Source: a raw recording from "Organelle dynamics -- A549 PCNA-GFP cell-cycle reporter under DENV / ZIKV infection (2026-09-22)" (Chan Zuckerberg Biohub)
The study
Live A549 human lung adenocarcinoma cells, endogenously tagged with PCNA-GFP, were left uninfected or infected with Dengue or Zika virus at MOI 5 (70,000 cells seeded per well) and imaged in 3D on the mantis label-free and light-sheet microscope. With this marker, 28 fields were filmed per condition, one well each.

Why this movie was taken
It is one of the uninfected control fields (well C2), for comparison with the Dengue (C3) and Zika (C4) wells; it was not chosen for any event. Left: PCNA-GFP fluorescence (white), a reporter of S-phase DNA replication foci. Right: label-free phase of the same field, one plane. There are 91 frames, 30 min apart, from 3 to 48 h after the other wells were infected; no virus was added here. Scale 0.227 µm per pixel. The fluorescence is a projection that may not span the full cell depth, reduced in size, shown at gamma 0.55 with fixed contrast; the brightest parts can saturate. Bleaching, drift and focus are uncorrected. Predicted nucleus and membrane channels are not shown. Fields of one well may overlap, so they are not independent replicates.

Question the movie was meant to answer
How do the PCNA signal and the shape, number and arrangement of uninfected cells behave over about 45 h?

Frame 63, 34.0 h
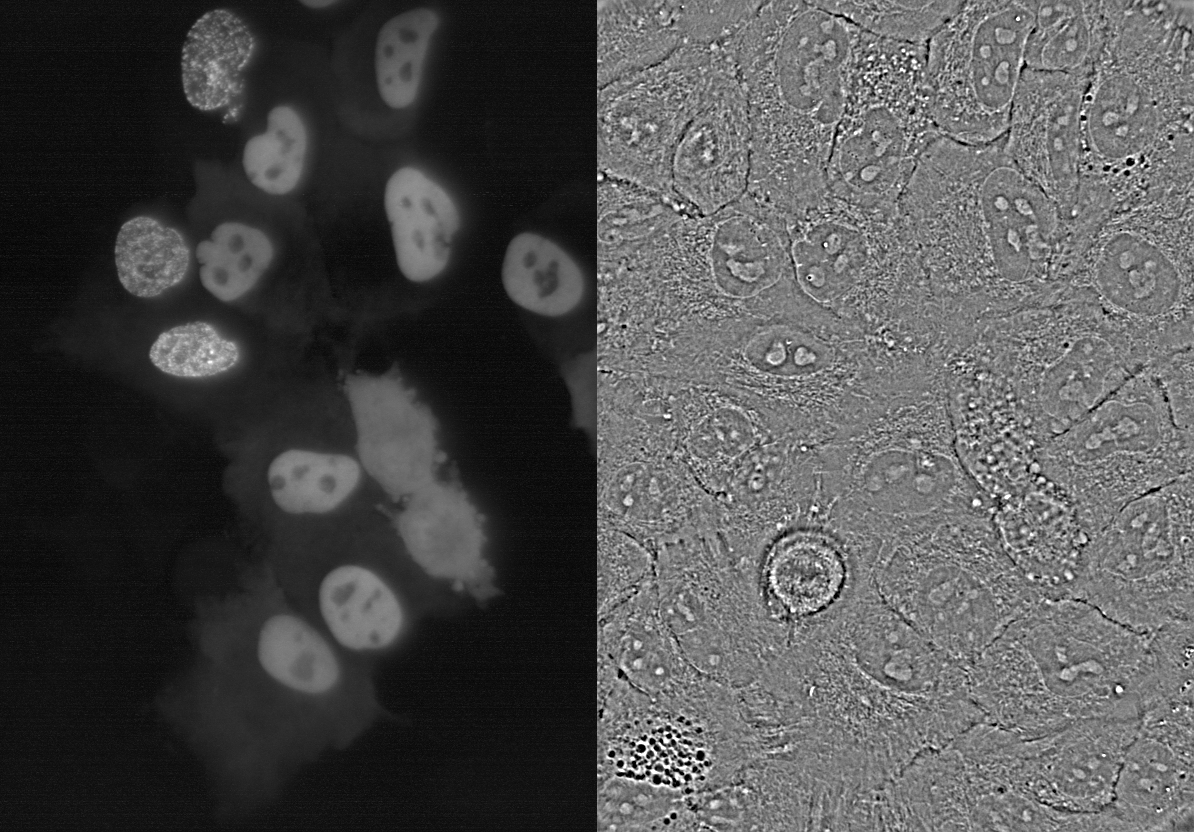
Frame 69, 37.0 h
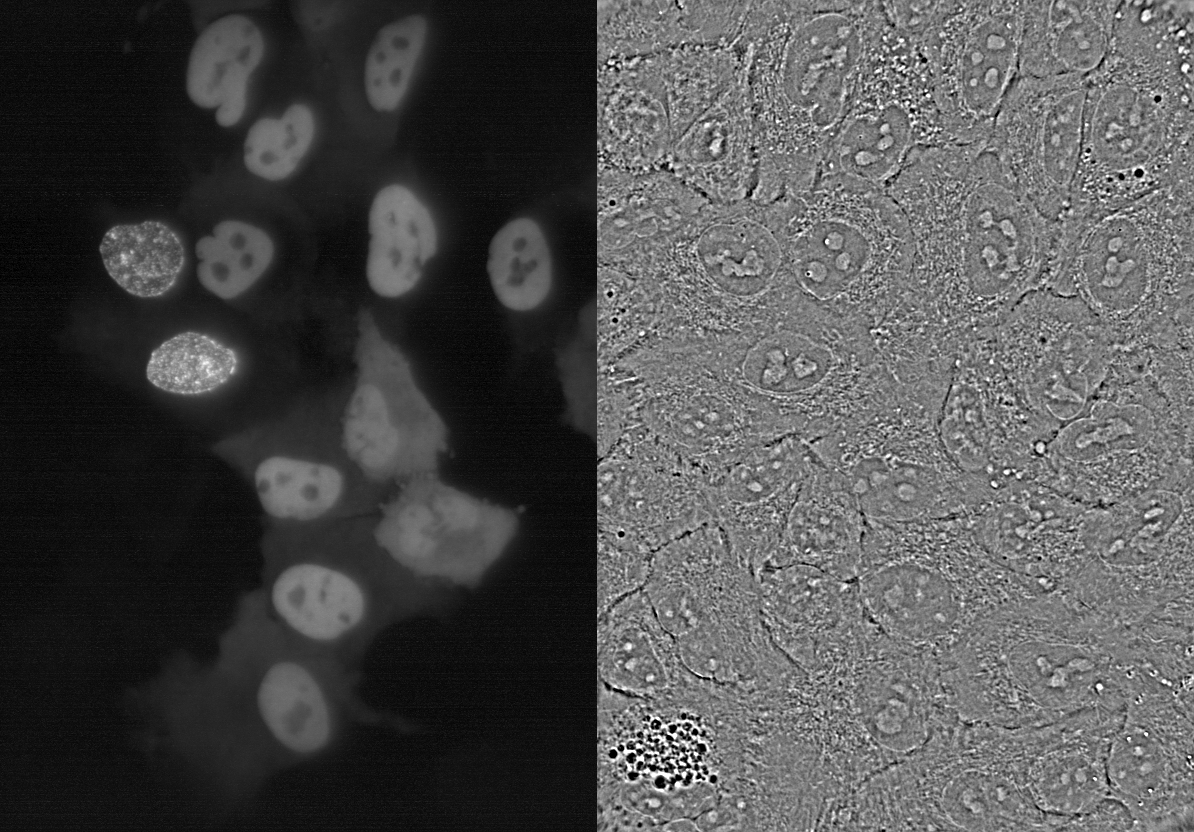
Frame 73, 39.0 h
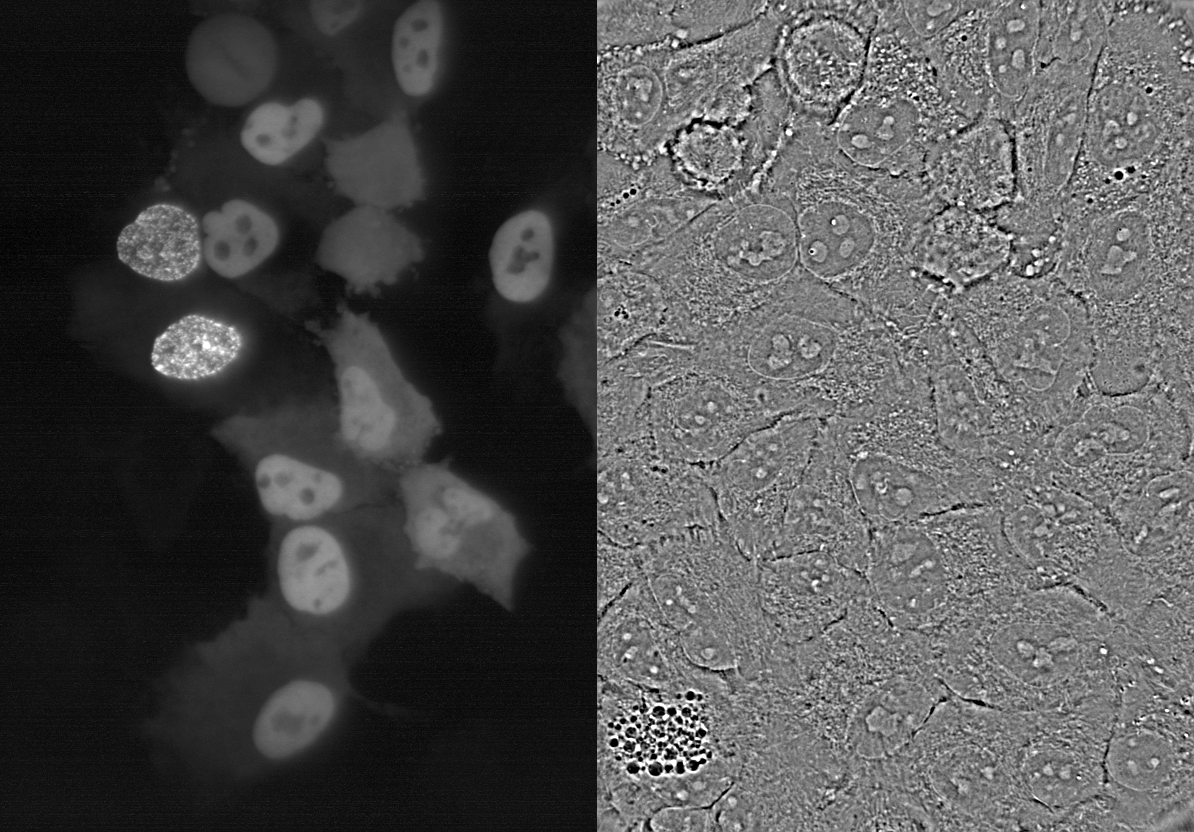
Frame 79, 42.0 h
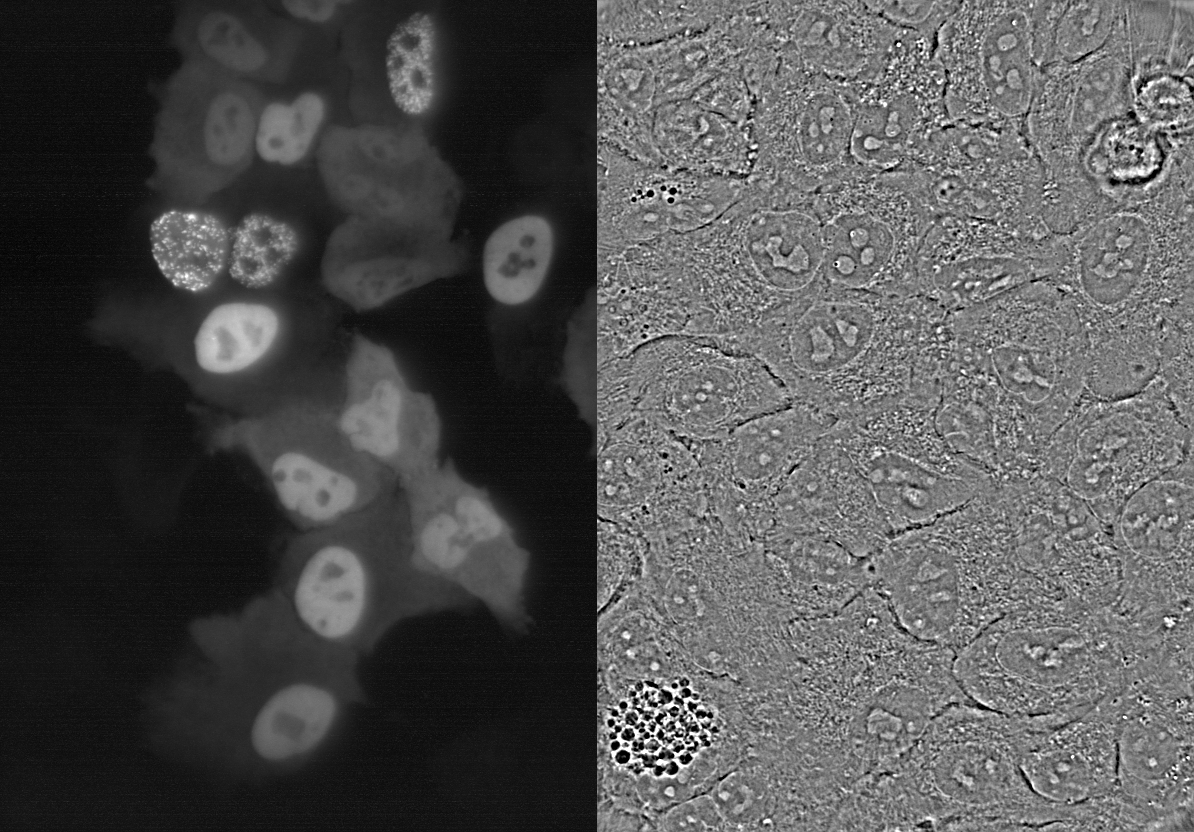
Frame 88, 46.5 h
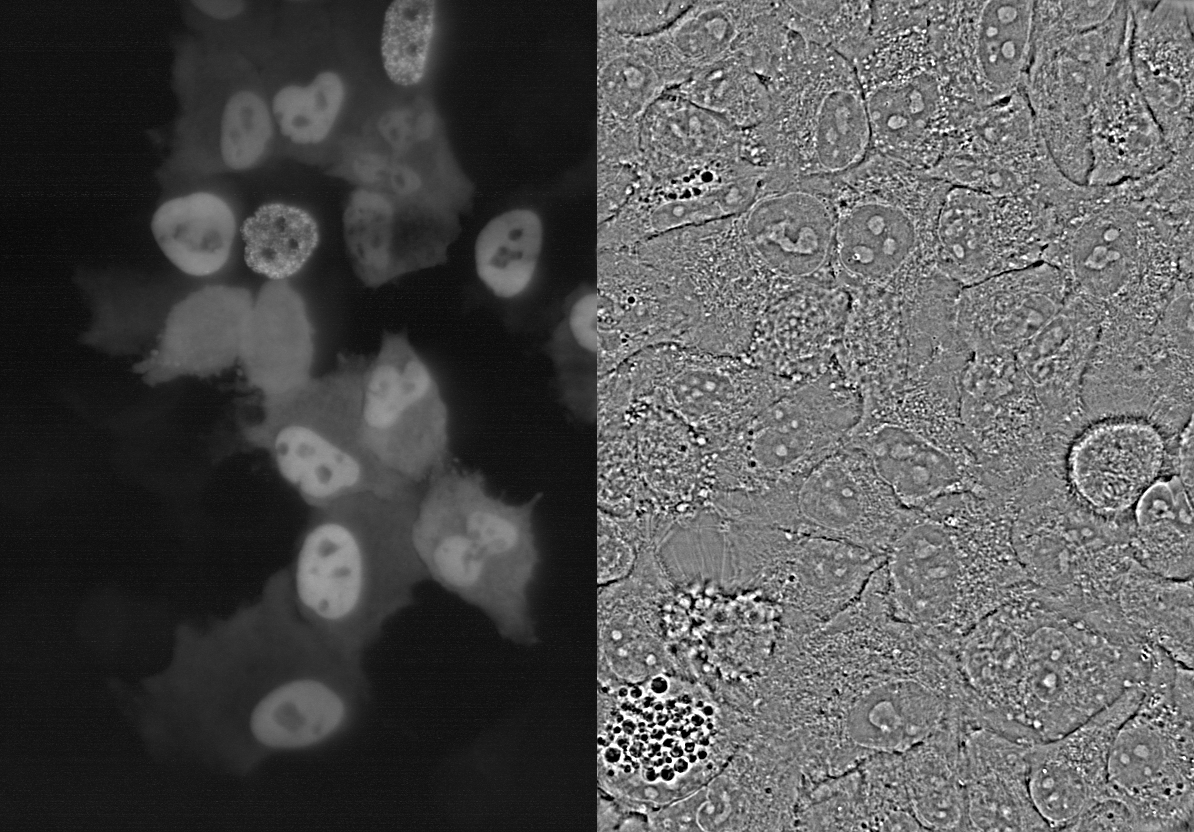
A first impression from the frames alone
Two nuclei, diffuse since 3.0 h, enter S phase almost together after at least 37.5 h. Seen: both nuclei are smooth with dark nucleoli and a cytoplasmic PCNA pool from 3.0 h to about 40.5 h, are mottled by 41.0 h and carry distinct foci by 42.0 h. They began as adjacent, similar cells at the top of the field and drifted apart. Known: sister cells often have correlated cycle timing, and quiescent cells can re-enter the cycle after long delays. Inference: they may be sisters born before filming that kept a shared inherited timer for more than 37 h, or both may have responded to one late cue such as a medium or density change. Two cells could also coincide by chance.

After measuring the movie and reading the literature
Two long-resting nuclei start DNA copying together
In one uninfected lung cancer culture, two cells (one pair, in 1 of 5 control fields examined) that had not copied their DNA for at least 37.5 hours began doing so within about an hour of each other, but their birth was not filmed, so whether they are sisters, share a timer or coincided by chance is untested.

First, what is missing: the birth of these cells was not filmed, no p21, p27 or CDK2 readout exists, and only 5 of 28 control fields were examined. Parentage, cause and any timer are therefore untested.

PCNA is spread through the nucleus in G1/G0 and gathers into foci when DNA replication begins. The claim was that two nuclei in an uninfected A549 field, diffuse since filming began, entered S phase almost together after at least 37.5 h.

The observation holds, for one pair. Both nuclei can be followed from frame 1, though the top-right one was partly above the field at about frames 25-46. Fixed-disc granularity was flat at frames 74-76. The top-right nucleus jumped at frame 77 (0.059 to 0.137); the cluster nucleus rose faintly at 77 (0.049 to 0.071) and clearly at 78 (0.127). Foci lasted to 48 h, neighbours stayed smooth and nothing saturated, so projection or display did not create it. Entry was at about 41 h, 0-1 h apart.

The interpretation cannot be settled. At frame 1 the nuclei lay 22 um apart with similar areas and a 1.4-fold signal difference, which does not decide because filmed sisters differ about as much. Divisions inside the films give a calibration. Of eight sister groups with at least one visible entry, three were within one frame (one of these is soft), four differed by 2-12 h and one by at least 26 h. Random cross-field pairs were within one frame in 13 of 303 cases. Outside field 0010, no non-sister same-field pair of 47 was that close, which speaks against chance; but this pair was selected for being synchronous, and no synchronous filmed sisters had waited beyond 8 h, apart from the 0010 neighbours (10 h) of uncertain pairing. I put sisters at 55%, coincidence at 35%.

A late cue is unlikely but not excluded. Two nuclei in field 0112 also began at frames 77 and 78. They are sisters about 8 h after division, pooled entries show no surge, and other long-diffuse nuclei in the main field did not react.

Long diffuse waits are ordinary here. The nearest opened papers cover both parts: A549 cells enter reversible p21-dependent quiescence (PMC11876327), and sister G1 lengths correlate at R=0.53 with twin and single arrests about equally common (PMC5364389), while many sisters diverge (PMC5464964). The record has no paper.

What is left is a single pair of unknown parentage with an unusually long wait; 0 of 4 other control fields repeated it. Lineages filmed from plating would be needed. I score it low.

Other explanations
1. Unrelated coincidence (about 35%). Independent uniform entries: a given pair falls within one frame 2% of the time; among the nine initially diffuse nuclei I read as entering in five fields, 57% for at least one pair anywhere. That 57% overstates this rival because most of those pairs lie in different fields. Only four same-field pairs exist (one each in main, 0020, 0112, 0010), giving about 8% (arithmetic from the 2%). For non-sister-coded same-field pairs, 9% of 67 were within one frame, but all six are in field 0010, where three involve neighbours of uncertain pairing that must include sisters; in the other four fields it is 0 of 47 (recount of the call-30 table). These counts speak against chance. For chance: the pair was selected because it was synchronous.
2. Pre-film sisters with correlated G1 (about 55%). For: adjacency at frame 1, similar area, both diffuse with cytoplasmic signal, sister base rate 2-3 of 8. Against: no birth seen; signal differs 1.4-1.6-fold, but known sisters from frame 12 differ about as much, so this does not discriminate; most filmed sisters differ by 2 h or more.
3. Late common cue such as medium or density (about 10%). For: two nuclei in 0112 also turn on at frames 77 and 78, exactly this time, in the same well. Against: those are sisters after ~8 h of G1 and count as one event; pooled entries by 15-frame bin show no surge (1, 4, 9, 5, 4, 5); other long-diffuse nuclei in the main field did not respond. No medium change is recorded.
4. Focus, projection, display or tracking artefact (<3%): neighbours smooth, foci last to 48 h.
5. Earlier S phase missed (<5%): B was partly out of view for about 10 h, but its visible part stayed smooth.

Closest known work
Nearest opened: PMC5364389 (passages): sister G1 lengths correlate (R=0.53); both sisters arrest in 16% (10/64) and one only in 14% (9/64) of mitoses, tied to inherited p21. Same: coordinated sister G1/arrest and frequent divergence. Differs: non-transformed cells, births filmed.
PMC11876327 (opened, passages): A549 and other NSCLC lines with endogenous mRuby-PCNA; about 21% of A549 cells drop CDK2 activity after mitosis in a p21-dependent way; prolonged G0/G1 and later re-entry. Same: line, kind of marker, reversible long G1. Differs: no paired entry after >37 h in the passages read.
PMC5464964 (opened, passages): endogenous PCNA as all-in-one reporter; 68% of sister cells developed distinct cyclin D1 kinetics and differed in G1 length. Same: readout, divergence. Differs: cyclin D1 is the subject.
PMC7018508 (opened, passages): cycle lengths similar in sisters, correlated to second cousins. Differs: total cycle length, not late G0 exit.
PMC6039982 (not opened): A549 pedigrees under a toxin. PMC8703172 (not opened): asynchronous quiescence in prostate cancer cells.
Left as new: one pair of unknown parentage that waited longer; no new principle.

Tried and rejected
Automatic segmentation and linking over five control fields found B's onset (frame 77) but fragmented A and missed entries clear by eye, so onsets were read from frame sheets. The threshold segmentation of A in a check merged with a focal neighbour after about frame 71 and gave a false gradual rise; it was replaced by fixed discs. Signal and size as a sister test were rejected because known sisters differ about as much. Phase at frames 1-4 shows no division figure joining A and B. The Dengue field gave no usable entries. The event table (28 events) is hand-read by one observer not blind to the question, incomplete at edges, and includes uncertain 0010 pairings; some entries are good only to 1-2 frames. The 57% chance figure was kept but demoted, since most of its pairs cross fields.

